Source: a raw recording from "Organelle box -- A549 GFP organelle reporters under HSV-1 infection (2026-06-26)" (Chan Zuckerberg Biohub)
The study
Live A549 human lung adenocarcinoma cells, each well carrying one GFP-tagged organelle marker, are left uninfected or given mCherry-tagged herpes simplex virus 1 at MOI 3 and imaged on a spinning-disk confocal.

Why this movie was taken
It is one of many fields in a survey of organelle reporters with and without virus, not chosen for what it shows. This is an infected field, well C5; for this marker there are 32 infected fields (wells B5, C5) and 9 uninfected (well A5). Top left: GFP-tagged G3BP1, a stress granule marker, maximum projection that may not span the cells' whole depth. Top right: label-free phase, one plane. Bottom left: viral mCherry, which fills infected cells, one plane. Bottom right: Hoechst (DNA), one plane. Seven frames, at 0, 3, 6, 9, 12, 15 and 18 h after virus was added; 0.352 µm per pixel. Fluorescence has gamma 0.7 and fixed contrast, and the brightest parts can saturate. There is no bleaching, drift or focus correction. Cells can move, divide or detach unseen between frames. Fields of one well may overlap.

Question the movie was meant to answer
Do G3BP1 distribution, cell shape, nuclei and viral mCherry signal change over 18 h after virus is added, and if so when and in which cells?

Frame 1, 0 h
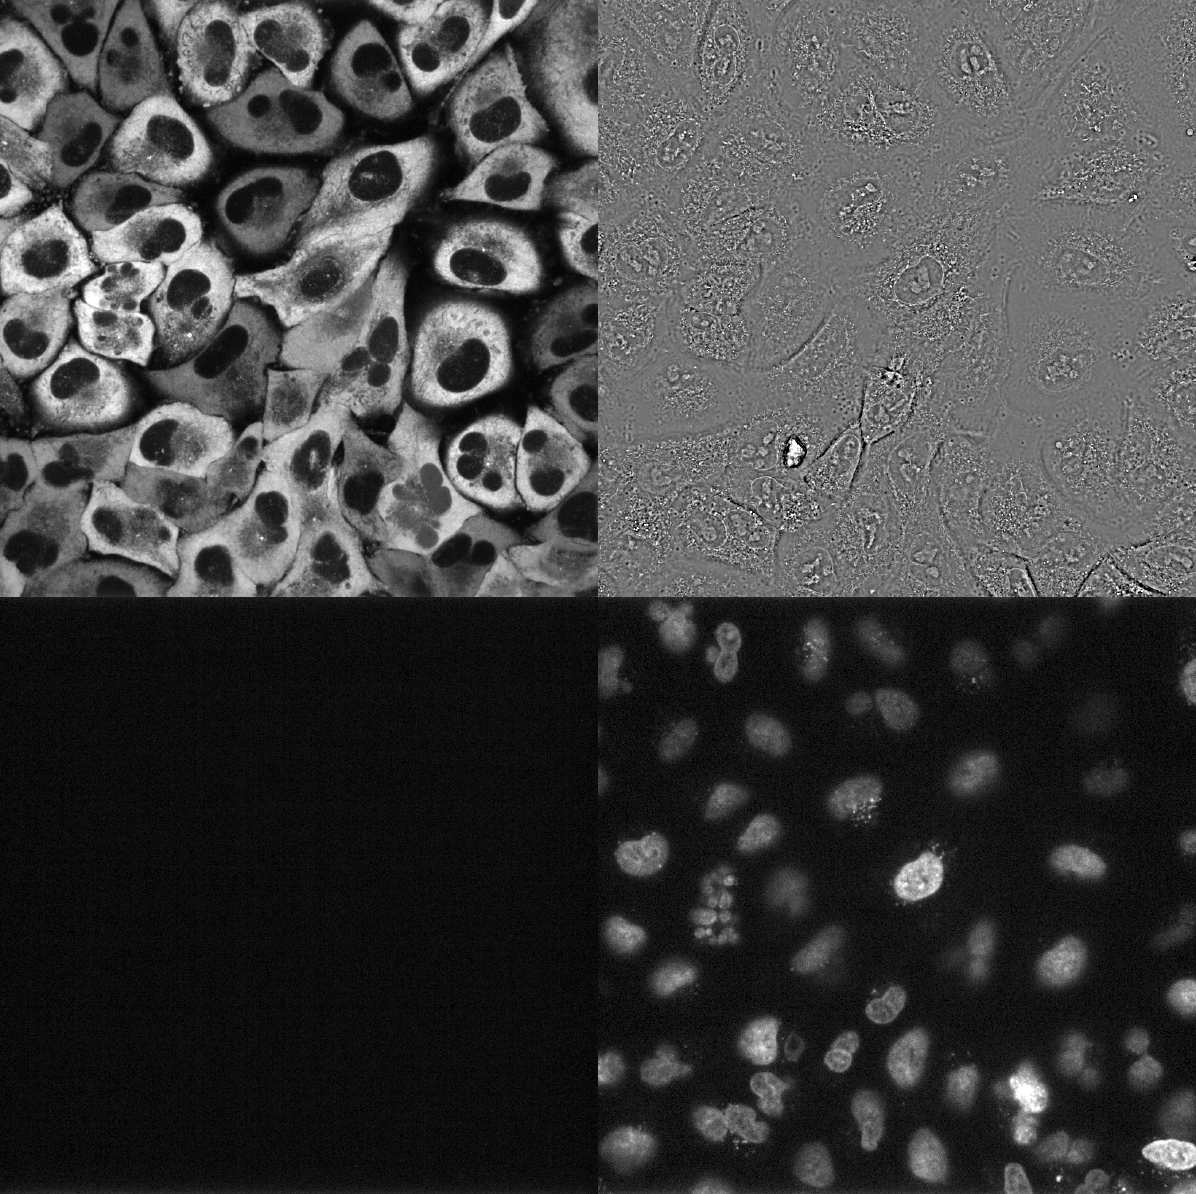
These A549 lung epithelial cells carry GFP-tagged G3BP1, an RNA-binding protein that normally stays dispersed in the cytoplasm. From other work, when stress stalls translation, for example through PKR sensing double-stranded RNA and phosphorylating eIF2α, G3BP1 binds the released mRNAs and condenses with them into stress granules. HSV-1 replicates its DNA in the nucleus and usually blocks this response, with Us11 and ICP34.5 countering PKR signalling and vhs degrading mRNA. The experiment therefore tests whether granules form or stay suppressed as viral mCherry appears and cells deteriorate.

At 0 h the cells look unstressed by this marker: G3BP1 fills the cytoplasm and leaves most nuclei dark, with only a few tiny puncta that do not amount to a clear granule response. Its level varies between neighbours, probably reflecting uneven reporter expression. No mCherry is detectable, as expected before viral genes are expressed. Most cells are flat and spread in a nearly continuous sheet.

The nuclei are already abnormal in places. Several are lobed or accompanied by micronuclei, and two adjoining cells hold clusters of small DNA bodies, perhaps after a faulty division. One multilobed nucleus contains unusually high G3BP1 signal, possibly from a leaky envelope or overlying cytoplasm in the projection. These defects predate any viral effect and must not later be credited to infection.

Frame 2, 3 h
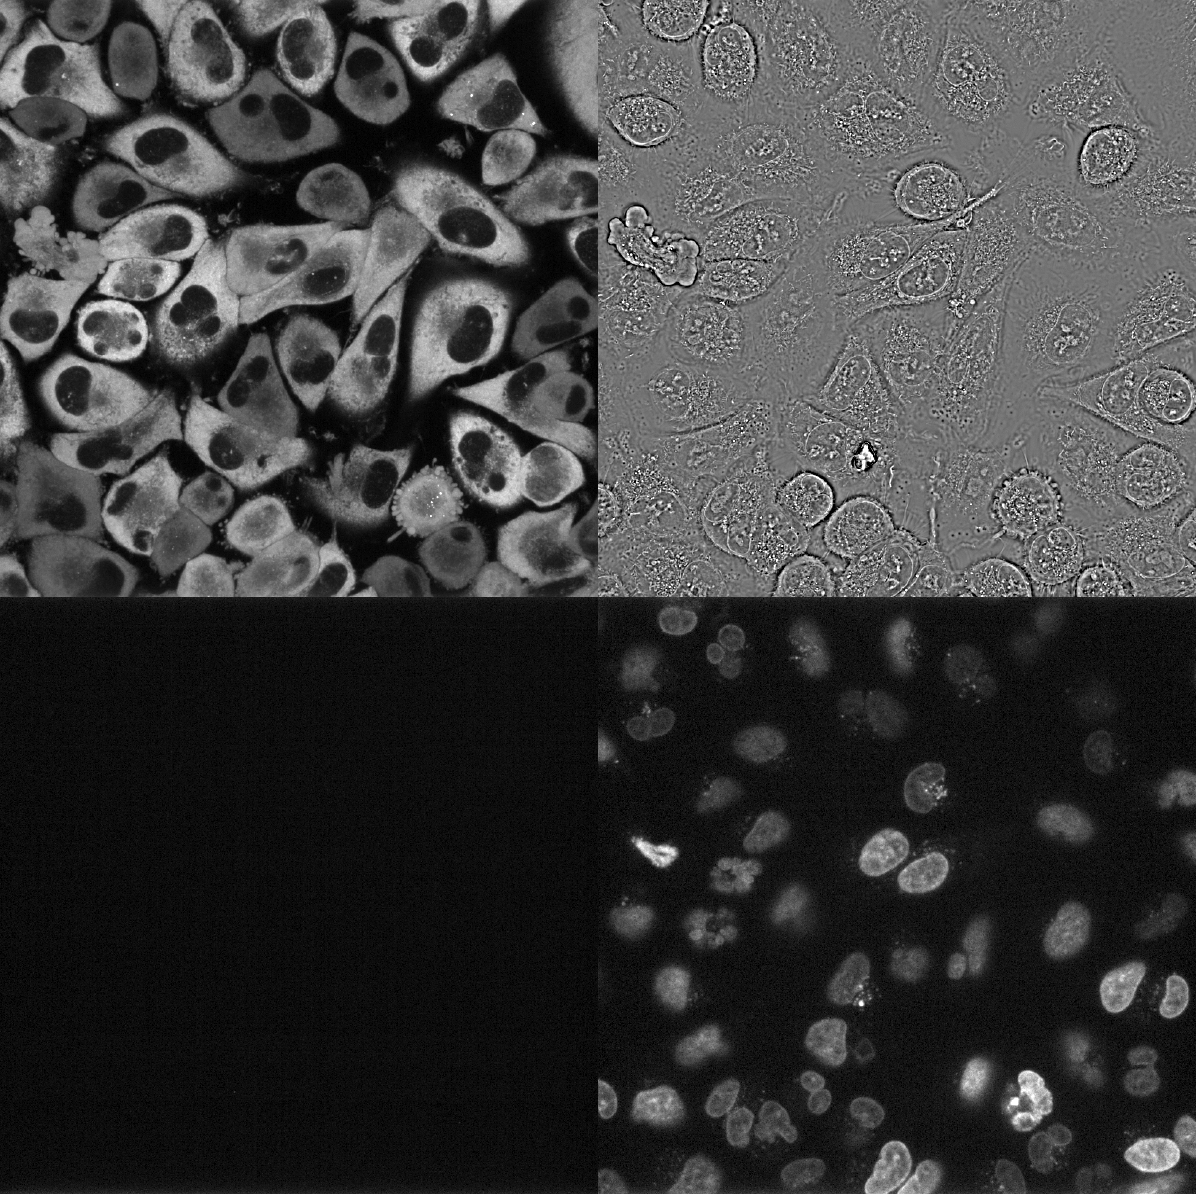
A subset of cells is pulling in its edges before viral mCherry is detectable. Roughly a quarter of the cells have rounded up and gaps have opened, cutting cell cover from about 82% to 75% of the field, while most cells are still flat. Uninfected wells of the same series, although sparser, keep spreading over this interval with no rise in rounding, so contraction more likely belongs to virus exposure, through early changes in cytoskeleton and adhesion, than to imaging; a difference in how the wells were handled remains possible. G3BP1 still fills the cytoplasm with no widespread granules, so contraction is not accompanied by a general stress granule response. Rounded cells show less nuclear exclusion, probably because thicker cytoplasm overlies the nucleus in projection.

Two cells are blebbing. One is the cell whose multilobed nucleus already held G3BP1 at 0 h; it has rounded up and carries a few bright G3BP1 puncta, perhaps granules or aggregates in a dying cell. The other is pinched into two blebbing lobes around one compact, bright strip of DNA, which could be a violent division or early apoptosis. Elsewhere, a bright nucleus seems to have been replaced by two similar nuclei in adjoining cells, probably a division completed between frames.

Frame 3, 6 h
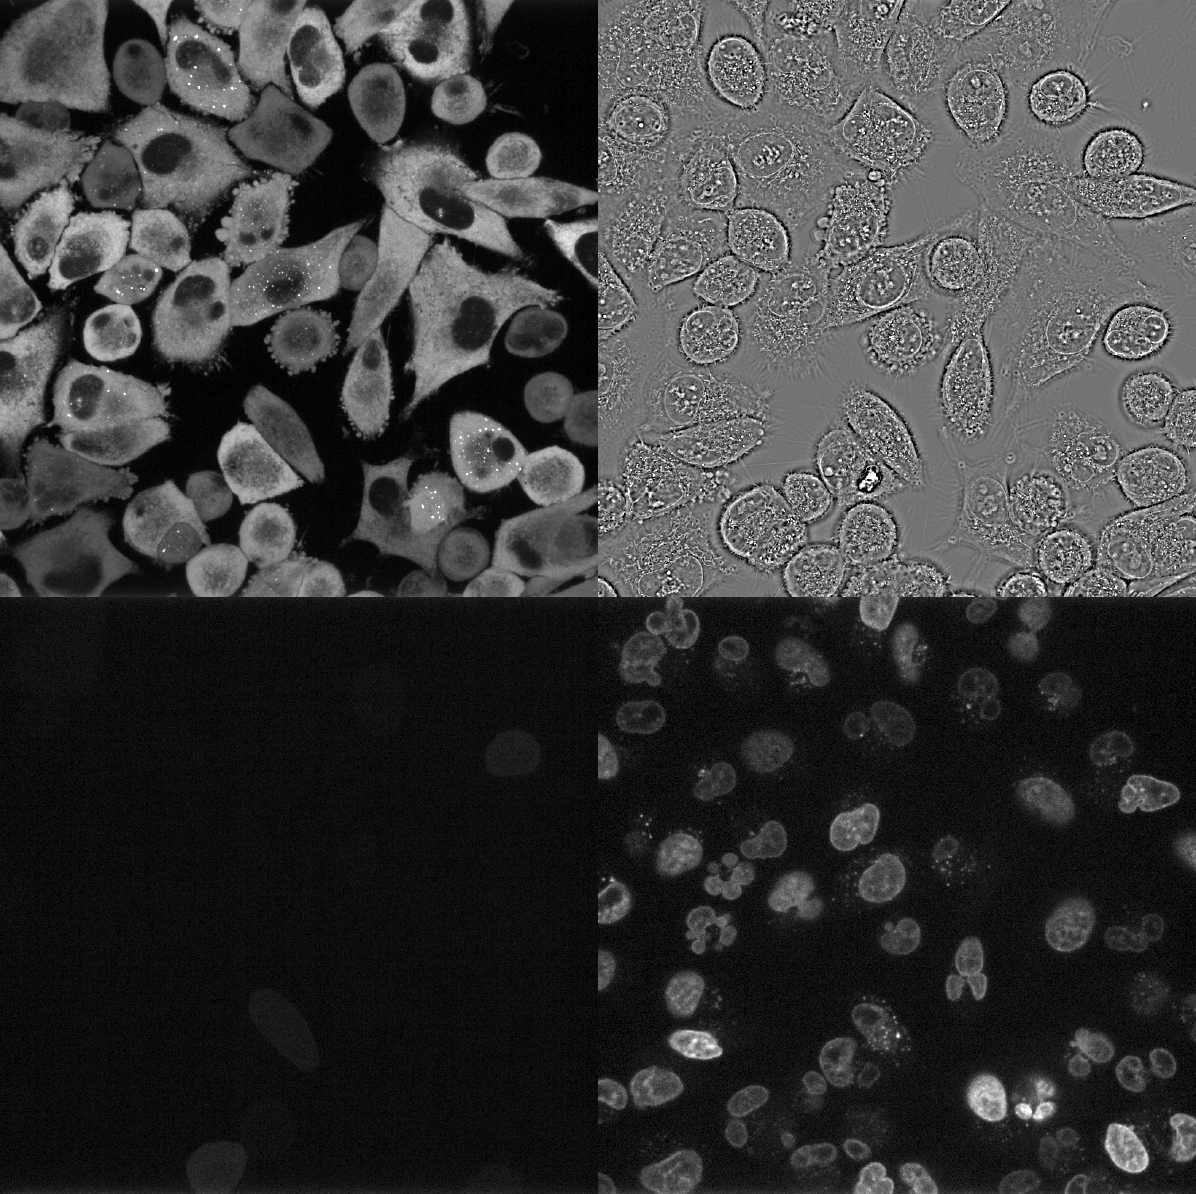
Infection has now crossed the threshold of viral gene expression in a few cells, while a separate subset assembles G3BP1 condensates. mCherry is faint but fills a handful of rounded, oval or spindle-shaped cells, whose G3BP1 stays diffuse. At least five cells without detectable mCherry carry discrete cytoplasmic puncta, including one of the two with clustered DNA bodies, which had no such array at 3 h.

This split would fit viral suppression of PKR signalling in productively infected cells, with granules forming where infection is stalled or less advanced. Uninfected wells show almost no such arrays, so the response probably depends on virus exposure, but the puncta cells could still be uninfected neighbours. Missing mCherry does not prove missing virus: at least one cell without mCherry already has a hollow nucleus with DNA at its rim, as replication compartments would produce. The small puncta could also be RNase L-dependent bodies, the form that dsRNA induces in wild-type A549 cells (PMC7008361).

Contraction has spread to mCherry-negative cells, several now blebbing, so it does not track reporter expression. Blebbing is not always terminal: two flattened cells with intact nuclei now occupy the site of the pinched blebbing cell, favouring a division over death. The cell with the multilobed nucleus instead has separate, bright DNA bodies and more puncta, which favours apoptosis.

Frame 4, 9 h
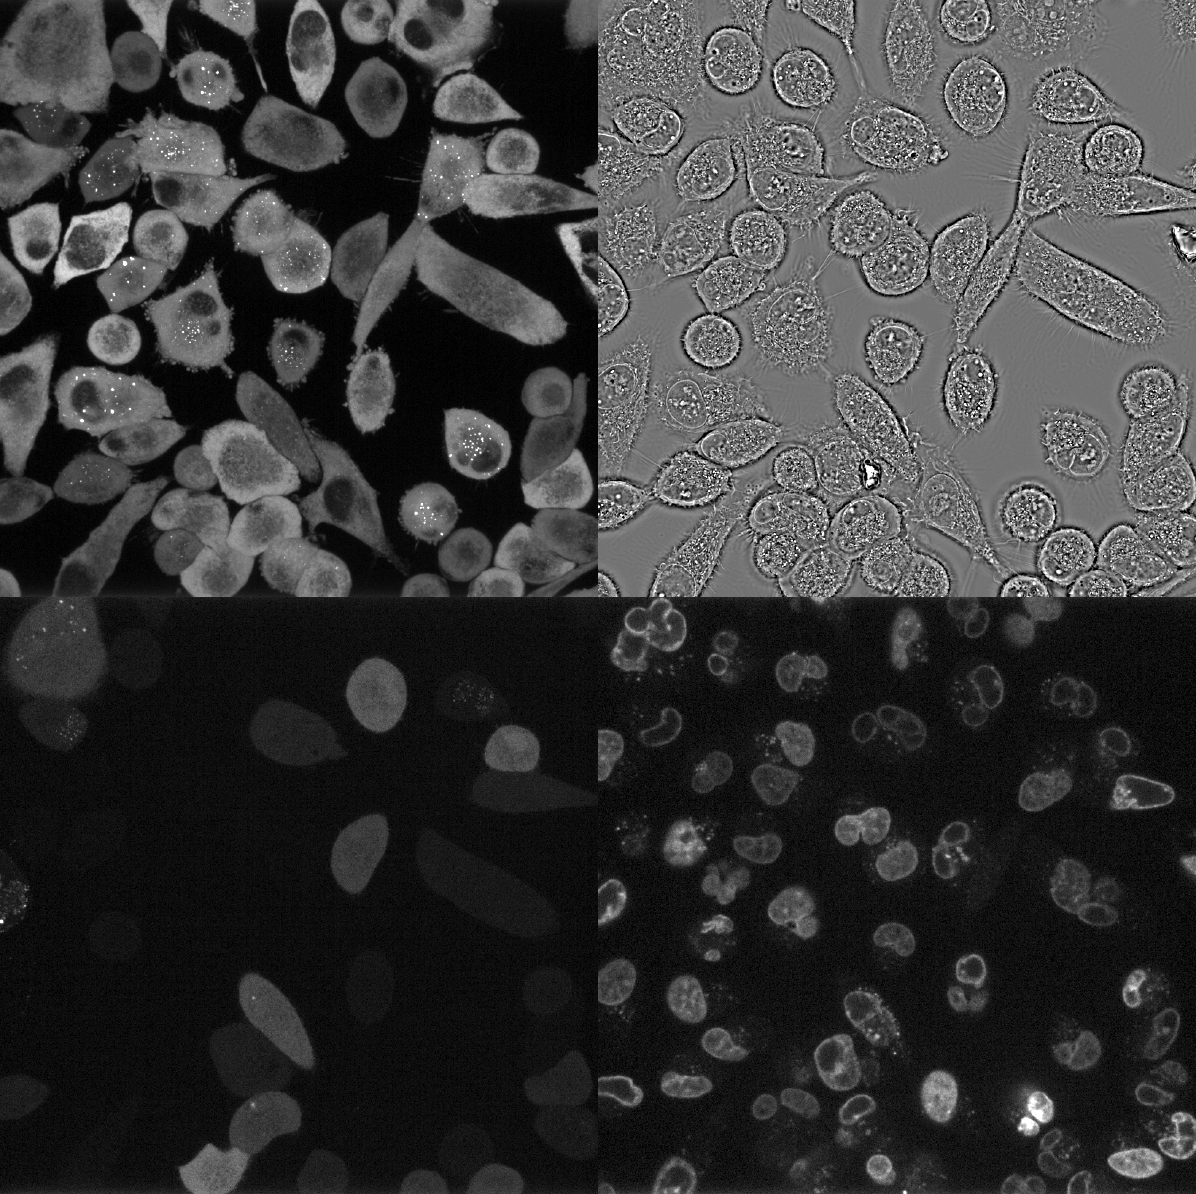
Viral gene expression is spreading and strengthening, and G3BP1 condensation is growing in largely separate cells. The spindle and oval cells that were faint at 6 h now fill strongly with mCherry, and many others have crossed the threshold, so mCherry-positive cells occupy about 30% of the cell area, yet their G3BP1 stays mostly diffuse. About a dozen cells without clear mCherry carry puncta, including a previously diffuse cell with two nuclei that has gained a juxtanuclear cluster.

The two neighbours with clustered DNA bodies have diverged: one keeps its granules without mCherry, while the other is faintly mCherry-positive and granule-free. No clear array lies in a strongly positive cell, which strengthens the case that productive infection suppresses condensation. Uninfected wells still show almost no arrays, so unrelated culture stress is an unlikely cause, although the granule-bearing cells may be infected below detection or uninfected neighbours of infected cells. Exceptions are small puncta in a few weakly mCherry-positive cells.

Several mCherry-positive cells now have hollow nuclei with DNA at the rim, probably viral replication compartments pushing host chromatin outward, as known for HSV-1 (PMC5378911). mCherry also appears as specks in a few cells, some with diffuse G3BP1, so those are not simply stress granules; they may be endosomal or lysosomal.

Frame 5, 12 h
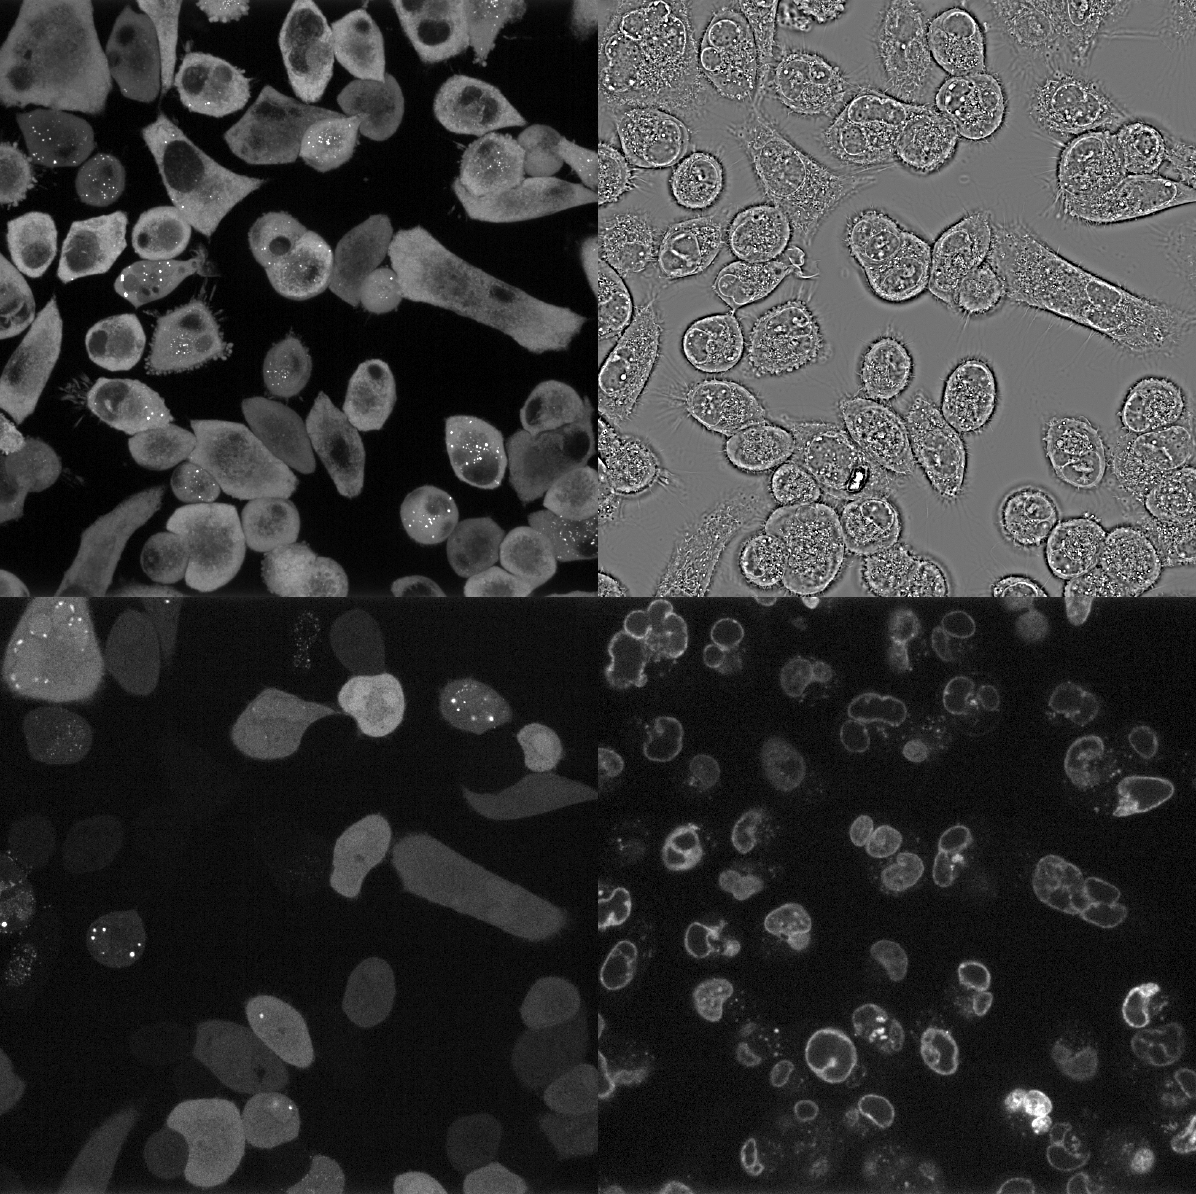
Viral gene expression is now accelerating within infected cells, and it still separates from G3BP1 condensation. mCherry-positive cells now cover about half of the cell area. The long binucleate cell has gone from faint to strong mCherry with diffuse G3BP1, while several cells without detectable mCherry keep their granules. The separation is not absolute: a few mCherry-positive cells, mainly weak ones, hold small puncta. Condensation has also receded, with about a third fewer clustered puncta than at 9 h. One mCherry-negative cell has lost nearly all of its puncta and a rounded pair most of its own, so granule loss need not follow clearly visible viral expression.

More nuclei now have DNA confined to a rim, consistent with expanding replication compartments. The mCherry-positive neighbour with clustered DNA now shows rimmed voids, while its partner keeps granules and has contracted. One small spindle cell without clear mCherry also has a newly hollow nucleus and diffuse G3BP1, so it is probably infected below reporter detection.

mCherry specks have enlarged in several cells, including one with diffuse G3BP1, probably through reporter accumulation in lysosomes. The dying granule-bearing cell has fragmented its DNA further, favouring apoptosis.

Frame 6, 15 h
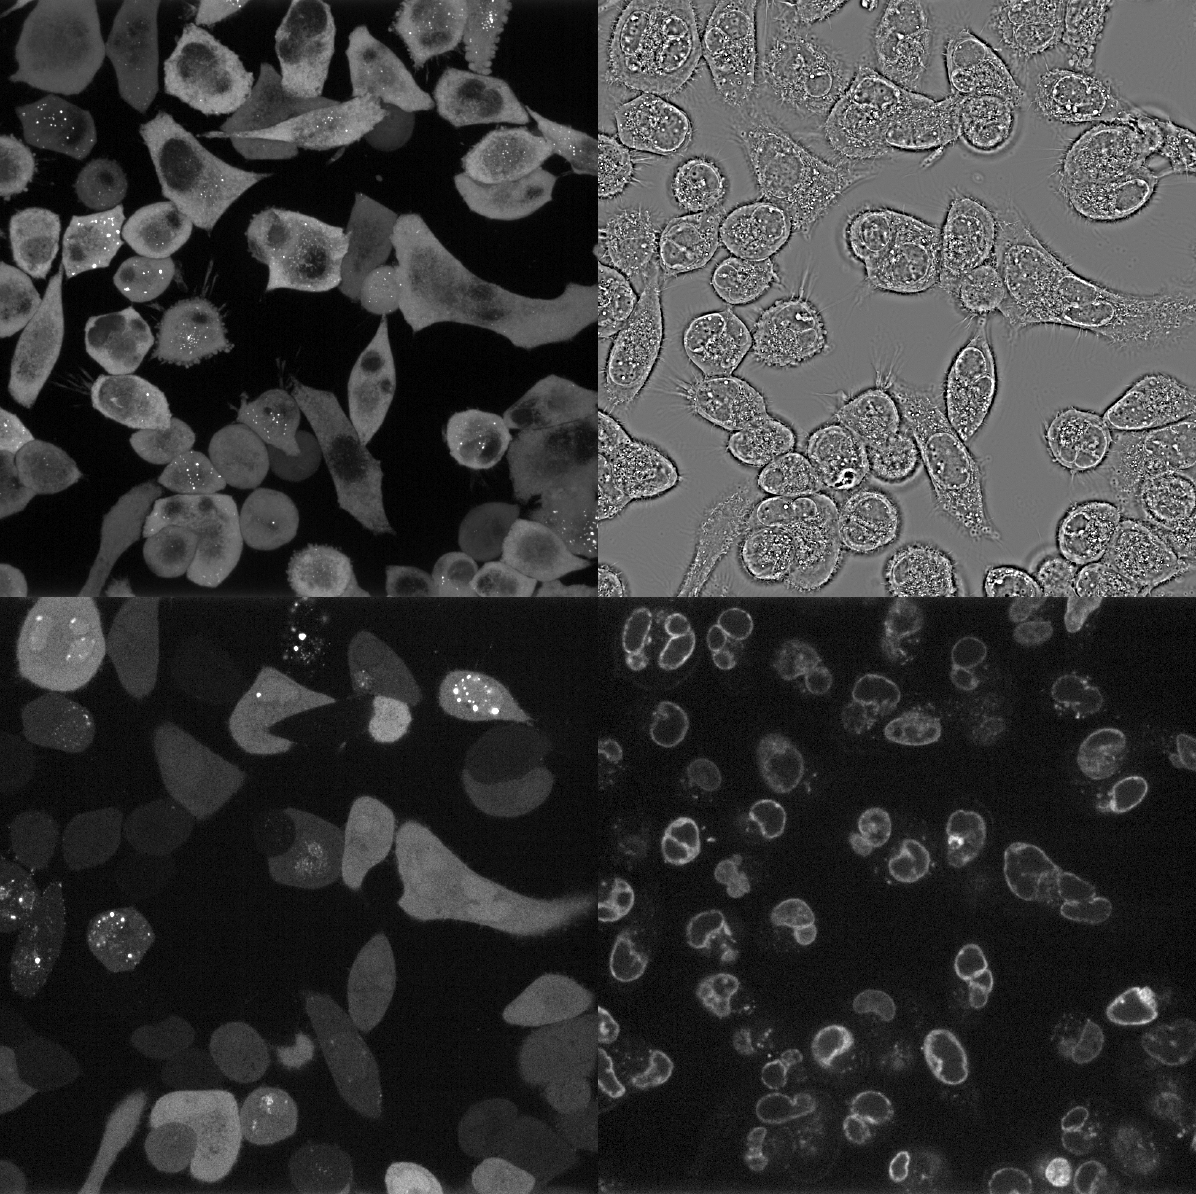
Infection keeps entering its reporter-expressing phase, and G3BP1 condensates now coexist with weak viral expression while remaining rare where expression is strong. The large polygonal cell beside a granule-bearing neighbour is now clearly mCherry-positive with diffuse G3BP1, but that round neighbour has lost most of its puncta without clear mCherry. Conversely, a faintly mCherry-positive cell that was diffuse at 12 h now holds many bright granules, and another positive cell keeps prominent ones. Strongly positive cells hold only a few percent of the clustered puncta although they make up over a third of the cell area. Suppression therefore looks dependent on dose or stage: the first visible reporter does not guarantee it. The spindle cell with the hollow nucleus has meanwhile become mCherry-positive, which shows that the reporter can lag nuclear remodelling.

Contraction is partly reversible in single cells, without net respreading of the sheet: several mCherry-positive cells have elongated, and the larger cell of the adjoining rounded pair has become angular, mCherry-positive and deeply indented by its round partner. These cells retain enough adhesion and cytoskeletal control to respread, so early rounding did not commit them to detach.

mCherry specks have multiplied and enlarged in cells with diffuse G3BP1, further supporting a lysosomal or aggregate origin. Rimmed nuclei remain common. The dying cell with fragmented DNA has left its site, either detached or displaced.

